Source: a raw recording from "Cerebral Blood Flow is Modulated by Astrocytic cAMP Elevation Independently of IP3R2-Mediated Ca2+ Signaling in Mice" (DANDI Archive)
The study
The authors ask whether a rise in cAMP in astrocytes, the cells that wrap the brain's blood vessels, changes vessel diameter, and whether that needs calcium release through the IP3 receptor type 2 (IP3R2). bPAC, a bacterial enzyme that makes cAMP under blue light, was expressed in mouse cortical astrocytes by AAV.

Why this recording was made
It is one of a collection of recordings comparing IP3R2 knockout and wild-type mice given a blue-light pulse; nobody chose it for what it shows. The mouse is an awake female IP3R2 knockout, 15 weeks old, with bPAC. Somatosensory cortex is seen from above with a one-photon macroscope. Left: fluorescence of Pink Flamindo in astrocytes, brighter when cAMP rises; vessels are dark and single cells are not resolved. Right: smoothed change from the first 18 s, mid-grey for none, white brighter, black dimmer (±14.1%). Blood volume, movement and bleaching also change brightness; motion and bleaching are not corrected. Blue light is on from 18.9 to 19.9 s; the even flash then is light leaking into the camera. The clip is an excerpt, 0 to 119.2 s, 150 frames about 0.8 s apart, each averaging four raw frames. Scale not recorded.

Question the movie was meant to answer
Without IP3R2, does the astrocyte cAMP signal or the appearance of the vessels change after the blue-light pulse, and if so when, where and in which direction?

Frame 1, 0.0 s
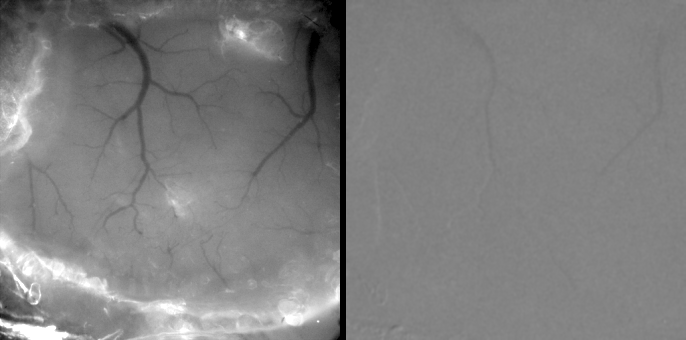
Astrocytes throughout this patch of somatosensory cortex are at rest, about 19 s before the blue pulse. Their endfeet wrap penetrating arterioles and capillaries and form the glia limitans beneath the surface vessels, so they can pass signals to the smooth muscle and pericytes that set vessel calibre. The pulse should make bPAC convert astrocytic ATP into cAMP, which Pink Flamindo would report by brightening. IP3R2 is the main route for IP3-driven calcium release from the astrocyte endoplasmic reticulum. Any vessel response in this knockout would therefore suggest that cAMP can act without that release, although the comparison with wild-type mice lies outside this movie.

The pooled astrocyte signal forms a diffuse glow, crossed by two large branching surface vessels that look dark because haemoglobin absorbs light. Their wide, smoothly tapering trunks are probably veins, but the image cannot settle this. The brightest patches, mostly at the margins, are probably window-edge or overlying tissue rather than active astrocytes.

The cortex is almost uniformly at its baseline level. The two trunks are slightly darker than their 18 s average and a lower branch is slightly paler; in an awake mouse this could be spontaneous blood-volume fluctuation or small brain movement, and precedes any stimulus.

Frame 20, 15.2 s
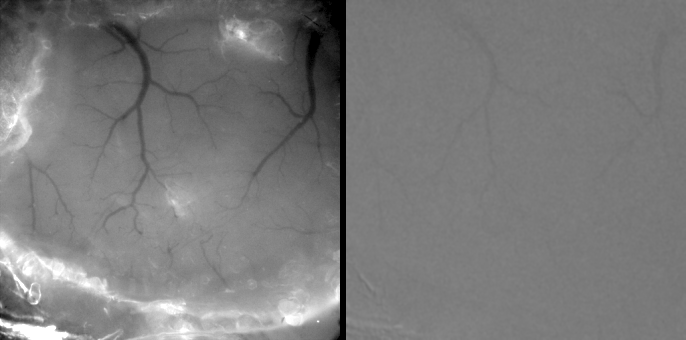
The astrocytes show no cAMP event before the pulse, while the surface vessels fluctuate spontaneously around their resting state. Both trees turn clearly pale at 3.2-4.0 s, darken at 7-8 s, then pale again around 10-11 s, the left tree first and the right joining by 11.2 s; by 15.2 s both are faintly dark once more. The darkness of the trunks against the tissue swings by about 10% either way. Less haemoglobin in the light path, from slight narrowing or reduced filling, would explain the pale phases, and more would explain the dark ones. In awake mice, slow arteriolar tone oscillations near 0.1 Hz and arousal-linked changes commonly do this, although these few swings cannot establish a rhythm. The vessels mostly change with one sign along their length, and the brain hardly moves sideways, which favours blood volume, but a focus shift remains possible.

The parenchyma brightens by about 1% as the trunks turn pale, as blood volume would produce, and otherwise drifts down very slightly and evenly, probably from bleaching rather than falling cAMP. Any post-pulse response must exceed these fluctuations and outlast them.

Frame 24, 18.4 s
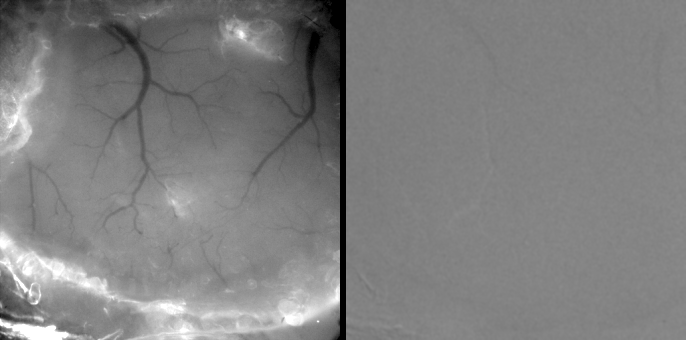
The astrocytes reach the last moment before the blue pulse without a detectable cAMP rise, and the vessels drift on around their resting state. The faint darkening of both surface trees at 15.2 s has largely faded by 16.8 s. The left trunk then darkens slightly again at 17.6 s while the right barely follows. By 18.4 s the upper left trunk is still faintly dark but its lower branches have turned slightly pale. A change in tone or filling that varied between segments could do this, but at this amplitude so could a slight tilt or focus shift in an awake brain.

The parenchyma steps up and down evenly between neighbouring frames and ends marginally brighter. That is within this flicker and too uniform to suggest local astrocyte signalling; bPAC has not yet been deliberately driven. This interval therefore adds to the unstimulated baseline: brief, sub-trunk vessel changes occur here without a blue pulse.

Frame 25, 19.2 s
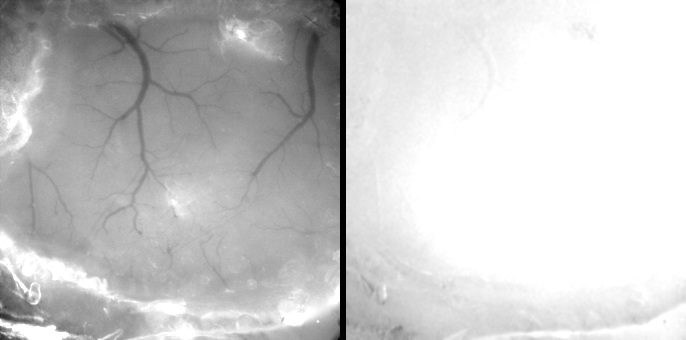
Blue light is now reaching the cortex, so bPAC in the astrocytes should be switching on, but this frame cannot show whether cAMP has risen. In other work, blue light absorbed by bPAC's flavin-binding domain activates its cyclase quickly. cAMP then builds up over seconds and outlasts the light, because the enzyme relaxes slowly and phosphodiesterases need time to clear the product.

The whole field brightens within one frame, including the non-neural margins, and the change map saturates over much of the cortex. That is the expected light leak, not Pink Flamindo. The fractional rise is smaller toward the left and the bright margins, probably because of uneven blue light and brighter starting signal there. It does not map where astrocytes are responding.

Both surface trees keep their course and show no obvious calibre change. Their weaker contrast and the left trunk's pale edge cannot be read as constriction while stray light is added.

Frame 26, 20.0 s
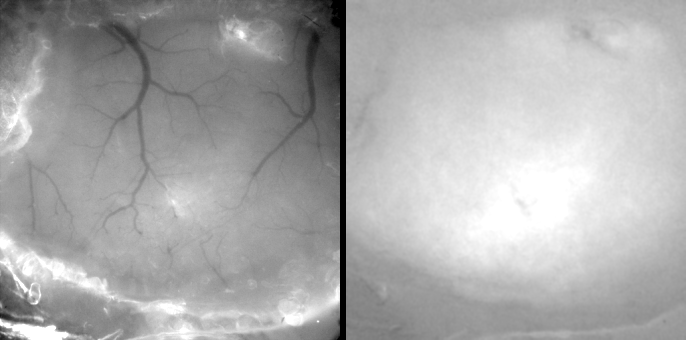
The astrocytes have probably begun raising cAMP, because a local signal remains now that the even flash has mostly gone. Pink Flamindo brightening is strongest in lower central cortex, just beyond the left vessel tree's lower branches, and fades outward through the parenchyma to near baseline in the non-neural margins. The flash was broader and reached those margins, so leftover leak alone would not give this pattern. The focus probably reflects where blue light and bPAC or sensor expression combine best. It cannot be placed in single cells, and blue light can also briefly brighten red fluorescent proteins like the one in this sensor, so persistence and further growth would better support cAMP.

If it is cAMP, this early rise does not need IP3R2, as expected for a cyclase driven directly by light. The surface trunks keep their calibre and barely stand out from the surrounding brightening, so no vessel response is evident yet.

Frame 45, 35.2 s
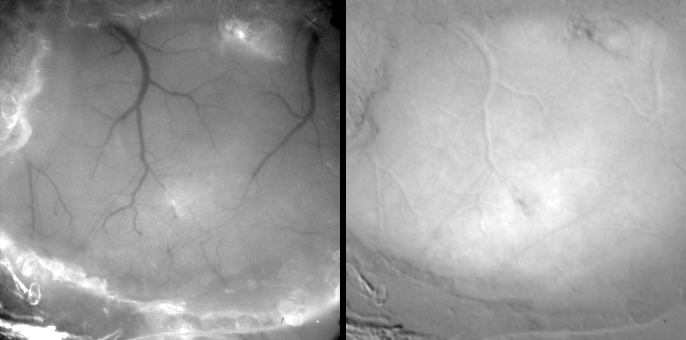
The astrocytes hold a raised Pink Flamindo signal for the whole 15 s after the light ends, which favours cAMP over flash residue. The cortex rises slightly further until about 24 s, then drifts down no faster than the non-neural margins, so the response itself is on a plateau, strongest in the lower-central focus. Blue light alone brightened this sensor little in HeLa cells without bPAC (PMC5544736), so a light effect on the sensor is a minor concern here.

The vessels change in two steps. From about 21 s both trees stand darker than the surrounding parenchyma, by up to 14% of their resting contrast, and they fluctuate but remain mostly dark until about 30 s. Two thin oblique vessels crossing lower cortex, hardly visible at rest, darken within 2 s of the light and stay dark. They are probably pial arterioles, since oxygenated blood absorbs little here, and slight dilation would darken them; sensor glow brightening around a lumen that holds none could do so too.

From 32.8 s the trunks turn pale just as the brain slips sideways by nearly a tenth of the left trunk's width, peaking at 34.4 s and giving paired light and dark edges at vessels and margins. Their total darkness merely returns to its resting value and their width does not shrink, so this paling is not constriction.

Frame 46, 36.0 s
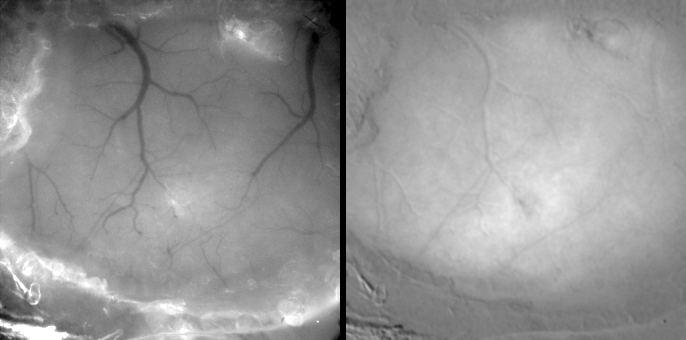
The vessels lose most of their paleness within 0.8 s, while the two thin oblique vessels of lower cortex darken further. Because these vessels were already dark, this deepens an existing change: the one running down and left from the lower fork reaches about twice its resting contrast. The whole parenchyma dims by about 2% in the same step, as more haemoglobin across the cortex would produce; cAMP clearance would be more gradual. A slight arteriolar dilation with rising blood volume fits both, and it comes 1.6 s after the brain's sideways slip peaked. In other awake mice, locomotion drives strong arterial dilation (PMC7556878), so the mouse probably moved or became aroused, although body movement is not recorded. A focus shift remains possible.

The brain has returned only part of the way, so the left trunk keeps a dark edge beside a pale one along much of its length. The trunk's total darkness stays near its resting value, and its paling was a brief displacement rather than a settled constriction. The astrocytes' lower-central Pink Flamindo signal persists, so the cAMP reading stands.

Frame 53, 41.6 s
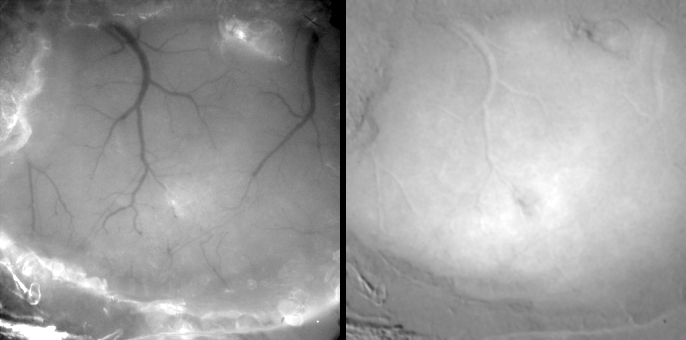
A brief rise in blood volume runs through the cortex and subsides, while the astrocytes' Pink Flamindo signal holds. The thin oblique vessels crossing lower cortex are darkest at 36-37 s, then recover by 39-41 s only about as far as their darkness before this episode, not to rest. The left trunk and its branches darken most clearly at 38.4 s, about 2 s later, then turn pale by 40.8-41.6 s, with the right trunk also pale. If the oblique vessels are arterioles and the trunks veins, a brief arteriolar dilation followed by venous filling would fit this order, although one episode cannot prove it. The later paling is small and lies within the trunks' range before the pulse.

The brain stays displaced since 33-34 s, so the paired light and dark edges along the left trunk now mark a held offset rather than fresh movement. The trunks show no narrowing, and I would not call this constriction.

The parenchyma ends slightly brighter than at 36.0 s, supporting haemoglobin or focus, rather than lost cAMP, as the cause of that dip. Sustained astrocyte cAMP remains likely without IP3R2.

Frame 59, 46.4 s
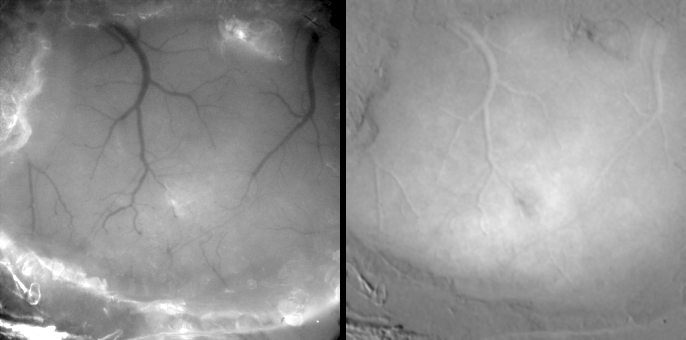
The surface vessels go through another brief darkening, then turn pale again, while the astrocytes' Pink Flamindo signal starts to ebb. The left tree darkens at 42.4–43.2 s, mainly along one trunk edge and in its lower branches. It begins to pale at 44.0 s and stays pale from 44.8 to 46.4 s, joined by the right tree and the small vessels near the left margin. Paling across separate vessels suggests less haemoglobin in the light path, through reduced filling or calibre, or better-oxygenated venous blood. Paired edges along the left trunk and at the tissue margins still implicate movement or focus, and no narrowing is evident in the fluorescence image, so constriction remains unproven.

The parenchyma ends modestly dimmer, but its lower-central focus remains well above baseline. Phosphodiesterases clearing cAMP as bPAC relaxes could explain this, although blood volume and bleaching may contribute. The persistent signal still suggests cAMP elevation without IP3R2; the vessel response keeps reversing.

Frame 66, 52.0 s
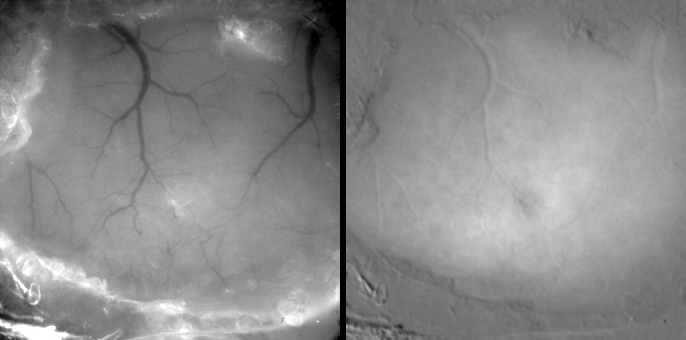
The astrocytes' Pink Flamindo signal keeps ebbing slowly, while the surface vessels reverse direction once more. The lower-central focus and surrounding parenchyma dim modestly over these 5.6 s but stay clearly above baseline. This continues the decline noted at 46.4 s and fits phosphodiesterases outpacing a relaxing bPAC, although bleaching and blood volume could add to it.

Both trees lose their paleness by 48.0 s. The left trunk and its right-hand side branch are darker than the tissue around them at 49.6–51.2 s, then partly blend back in by 52.0 s. Refilling or slight dilation could do this, but the dark line lies beside a paler one along both trunks, so a small sideways shift contributes. The fine vessels near the left margin do not follow cleanly and are still pale at 52.0 s.

The paling at 44–47 s was therefore also transient. Swings of a few seconds occurred before the pulse too, so sustained constriction or dilation remains unsupported here.

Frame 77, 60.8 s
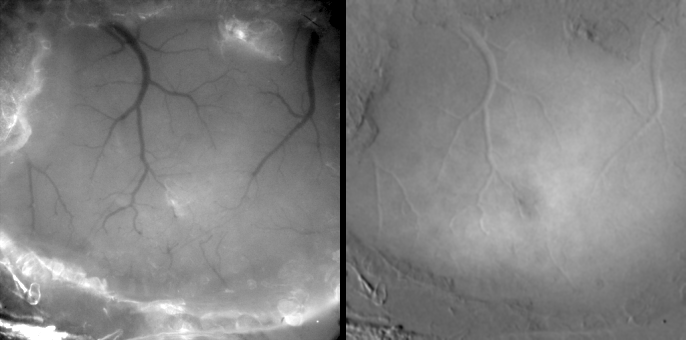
The astrocytes clear their cAMP unevenly. Pink Flamindo keeps falling in left cortex, which has lost more than half of its response by 60.8 s, while the lower-central focus and the tissue just right of it hold most of theirs and fade little more than the non-neural margins do. In frog oocytes bPAC activity decays with a time constant of about 10 s after a flash (PMC8522238), so 40 s after the pulse the remaining course probably depends more on phosphodiesterase clearance, and on how much cAMP each region first made, than on bPAC shut-off. Part of the overall dimming is shared with the margins and is probably bleaching.

The left trunk and its lower fork are slightly dark around 53.6 s, are mixed light and dark through 59.2 s, then turn pale along most branches by 60.8 s, with the right tree. The brain begins another sideways slip at this moment, dark edges flank the pale trunks, and the trunks' total darkness stays within a few percent of rest without narrowing. Displacement therefore explains most of this paling, and constriction is unsupported. The oblique vessels of lower cortex have nearly returned to their resting contrast.

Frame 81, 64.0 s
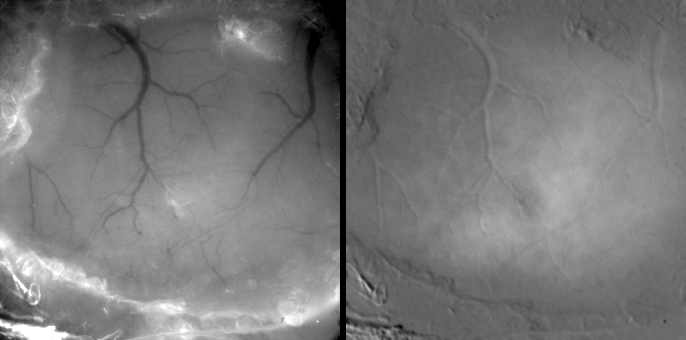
The cortex goes through a brief loss and then gain of blood as the brain makes its largest sideways slip of the recording so far. At 61.6 s the brain is displaced by more than a tenth of the left trunk's width, both vessel trees are palest, and the parenchyma brightens by about 1.5%. The trunks' darkness, summed across their width so that sideways shift largely cancels, still falls by about 10%, though blur could exaggerate this. Large cerebral draining veins lose haemoglobin at locomotion onset in other awake mice (PMC11931294), so brief venous emptying is plausible if these trunks are veins and the mouse moved.

The parenchyma then dims by about 3% within 2.4 s, with its left part falling below baseline, and the two oblique vessels of lower cortex reappear as dark lines by 63-64 s. That reversal is too quick for cAMP clearance, and repeats the order of the 34-36 s episode: displacement, then dark oblique vessels and dimmer tissue about 2 s later. Arousal- or movement-linked arteriolar dilation fits; a focus shift remains possible. The trunks return to near their resting darkness but keep pale and dark edges because the brain stays offset. The lower-central Pink Flamindo focus is weaker but still elevated.

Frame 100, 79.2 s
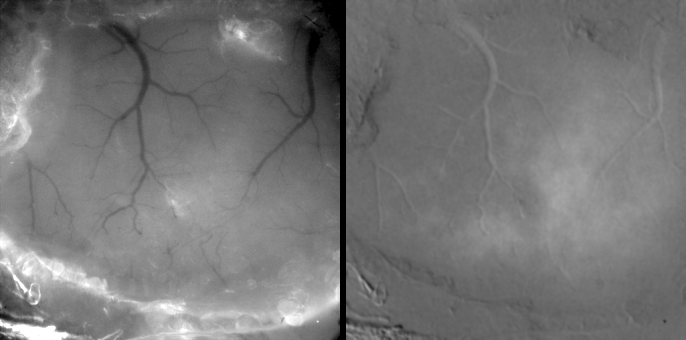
The astrocytes' cAMP signal contracts to its strongest sites while the vessels keep fluctuating. Pink Flamindo stays raised in two patches, one between the two trees and a weaker one around the left tree's terminal branches, whereas left cortex is slightly below baseline. Because the non-neural margins have dimmed even more, that undershoot is probably bleaching; left cortex still lies about 1% above them, so its astrocytes have nearly, rather than fully, lost the response.

The left trunk and most branches look pale beside the tissue throughout, as does the right trunk more faintly, but this does not show a settled vascular state. The brain holds a nearly constant sideways offset over this period, which keeps a pale edge along each trunk. The trunks' total darkness meanwhile returns to rest several times, including 67 and 76 s, and dips by more than 10% only briefly at 78.4 s. The dip could mean less blood or better-oxygenated venous blood, but it is no deeper than the pale phase before the pulse and no vessel narrows.

The oblique vessels' darkening fades by about 68 s in one and 74 s in the other, so any dilation there was transient. The parenchyma brightens slightly at 66.4 s, probably from lower blood volume, then dims slowly.

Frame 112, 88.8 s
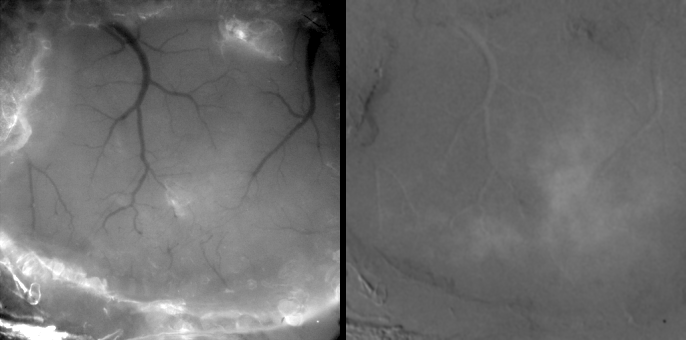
The astrocytes' Pink Flamindo signal continues to fade, about 69 s after the pulse, while the vessels return towards their resting appearance. The patch between the two trees weakens gradually but still stands above the surrounding cortex, as does the fainter patch around the left tree's terminal branches, fitting continued cAMP clearance. Most of the remaining cortex is now below baseline. Because the non-neural margins dim as much, bleaching probably accounts for this, and it should not be read as cAMP falling below rest.

Both trees are palest at 80.8-81.6 s, when light and dark edges also sharpen along fine vessels and at the margins: the brain slips sideways briefly, then settles closer to its starting position by 82.4 s. The paleness drops, and by 84-85.6 s the left trunk blends in and its total darkness is at rest, while the right tree's long lower branch shows a dark edge. Faint paleness returns at 87.2 s and persists weakly in the trunks. Part of the earlier steady paleness was therefore displacement, and the rest is fluctuation of the size seen before the pulse. Refilling or returning tone could explain the fading, but no change in calibre is established.

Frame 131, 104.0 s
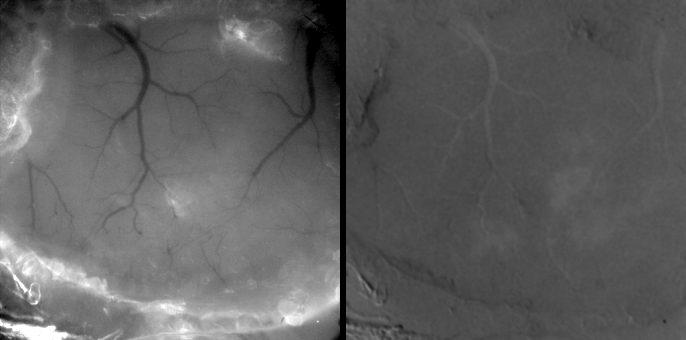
The astrocytes' cAMP signal is near the end of its decay, while the vessels go through another abrupt change as the brain moves. The Pink Flamindo patch between the two trees stays clear at 91 s, then fades to a faint patch by 104 s, about 84 s after the pulse, only 1-2% above left cortex; the patch around the left tree's terminal branches is fainter still. Continued cAMP clearance fits this, with bleaching contributing as the cortex slips below baseline together with the margins.

The left trunk shows faint mixed light and dark edges at 91-96 s and nearly blends in by 99-100 s. At 101.6 s the brain slips sideways again, and both trees and the fine left-margin vessels turn strongly pale together with sharp edges. The edges soften by 102.4 s as the brain settles, yet the trunks stay about 7-14% less dark than at rest through 104.0 s, without narrowing. Brief venous emptying at a movement of the mouse would fit, as at 61.6 s, with blur as an alternative.

The parenchyma then dims by nearly 2% at 104.0 s, possibly as blood volume rises. The two oblique vessels that darkened after earlier slips are at most faintly darker here; the pale fine line at the lower rim is a different vessel, dark at rest like the trunks.

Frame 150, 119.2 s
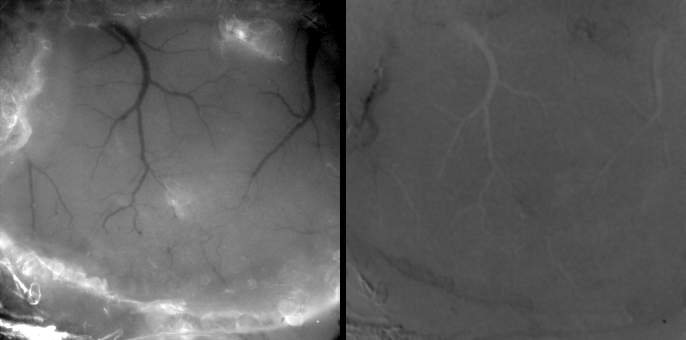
The astrocytes' cAMP signal has faded almost completely by about 99 s after the pulse. The Pink Flamindo patch between the two trees is still faintly visible at 106-112 s, under 1% above left cortex by 112 s, then no longer separates from the surrounding cortex by 119.2 s. The loss of this local contrast fits cAMP clearance, while bleaching probably explains why the whole cortex, like the non-neural margins, now sits about 5% below baseline.

The vessels swing once more. The left trunk shows mixed light and dark edges at 106-112 s, then pales along its full width by 114.4 s, and both trees stay about 10% less dark than at rest to the end. This is the longest such phase here, about 5 s, and comes without a fresh sideways slip. Less haemoglobin or better-oxygenated blood therefore fits better than movement, with focus as an alternative. The trunks do not narrow, the oblique vessels of lower cortex do not pale, and 95 s after the pulse there is little to tie this to the light.

Without IP3R2, then, astrocyte cAMP probably rose promptly, held for tens of seconds and decayed by about 100 s after the pulse. Neither constriction nor dilation of the trunks is established, and IP3R2's role needs wild-type comparison.

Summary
Astrocytes wrap cortical vessels and can influence the smooth muscle and pericytes that set vessel calibre. Here bPAC should make astrocytic cAMP under blue light, and Pink Flamindo reports it, without IP3R2's calcium release. Before the pulse (0–18.4 s) the astrocytes showed no cAMP event, while the surface vessels' contrast already swung by about 10%. At 19.2 s light leak masked the signal. At 20.0 s a regional rise remained, strongest in lower central cortex. Measured against the non-neural margins it held a plateau of about 8–10% until roughly 35 s, fell to half by about 55 s in left cortex but only by about 78 s between the trees, and had gone by 119.2 s. That outlasts the roughly 10 s decay of bPAC activity in oocytes (PMC8522238), so slow clearance of a large cAMP load probably shapes it. The trunks were darker than the tissue at 21–30 s, and two thin oblique vessels darkened within 2 s of the light. The brain slipped sideways at 33–34 s and stayed offset, with further slips at 61.6, 80.8 and 101.6 s, giving much of the trunks' later paleness and paired edges.

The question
The movie answers this partly. Astrocyte cAMP probably rose promptly without IP3R2: the signal at 20.0 s persists at 46.4 s, remains between the trees at 64.0 s and is lost by 119.2 s. Blue light alone brightened this sensor little in HeLa cells (PMC5544736). The vessels' appearance changed, first darker than the tissue (21–30 s), later more often paler (61.6, 78.4, 102.4, 114–119 s). The trunks never narrowed measurably, and their contrast mostly stayed near its pre-pulse range, apart from the early darkening and slightly deeper late paling, so neither constriction nor dilation of them is established. The oblique vessels may have dilated slightly. Other recordings of this collection, two wild-type and three knockout, show a similar cAMP rise over tens of seconds, with vessels darkening in most and paling in one knockout. These few cannot show whether IP3R2 matters, and no recording without bPAC was available.

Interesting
1. Two thin oblique vessels of lower cortex, nearly invisible at rest, darkened from 20.8 s, deepened at 36 s and 64 s about 2 s after the brain slipped, and recovered by about 68–74 s. They may be arterioles dilating after the light and again with movement or arousal. Moderate confidence in the pattern, low in the cause: a second recording of the same field, with a comparable cAMP rise, showed much weaker darkening. That argues against simple glow around an unlabelled lumen, but also against a reliable cAMP effect. Two-photon diameter imaging with body movement recorded would test it.

2. The cAMP focus surrounds a bright patch near the left tree's lower fork that itself changed less (20.0, 46.4 s). The patch gained nearly as much light in absolute terms, so steady extra brightness, perhaps autofluorescent or damaged tissue at the AAV injection site, dilutes its fractional change. Moderate confidence in the pattern, low in the cause. Histology for bPAC, sensor and GFAP would test it.

3. Left cortex lost its response about 20 s sooner than the region between the trees, even relative to the margins. Smaller initial cAMP production, faster clearance or sensor saturation in the focus could explain it. Moderate confidence in the pattern, low in the mechanism. Graded light pulses and a phosphodiesterase inhibitor, with haemodynamic correction, would separate these.

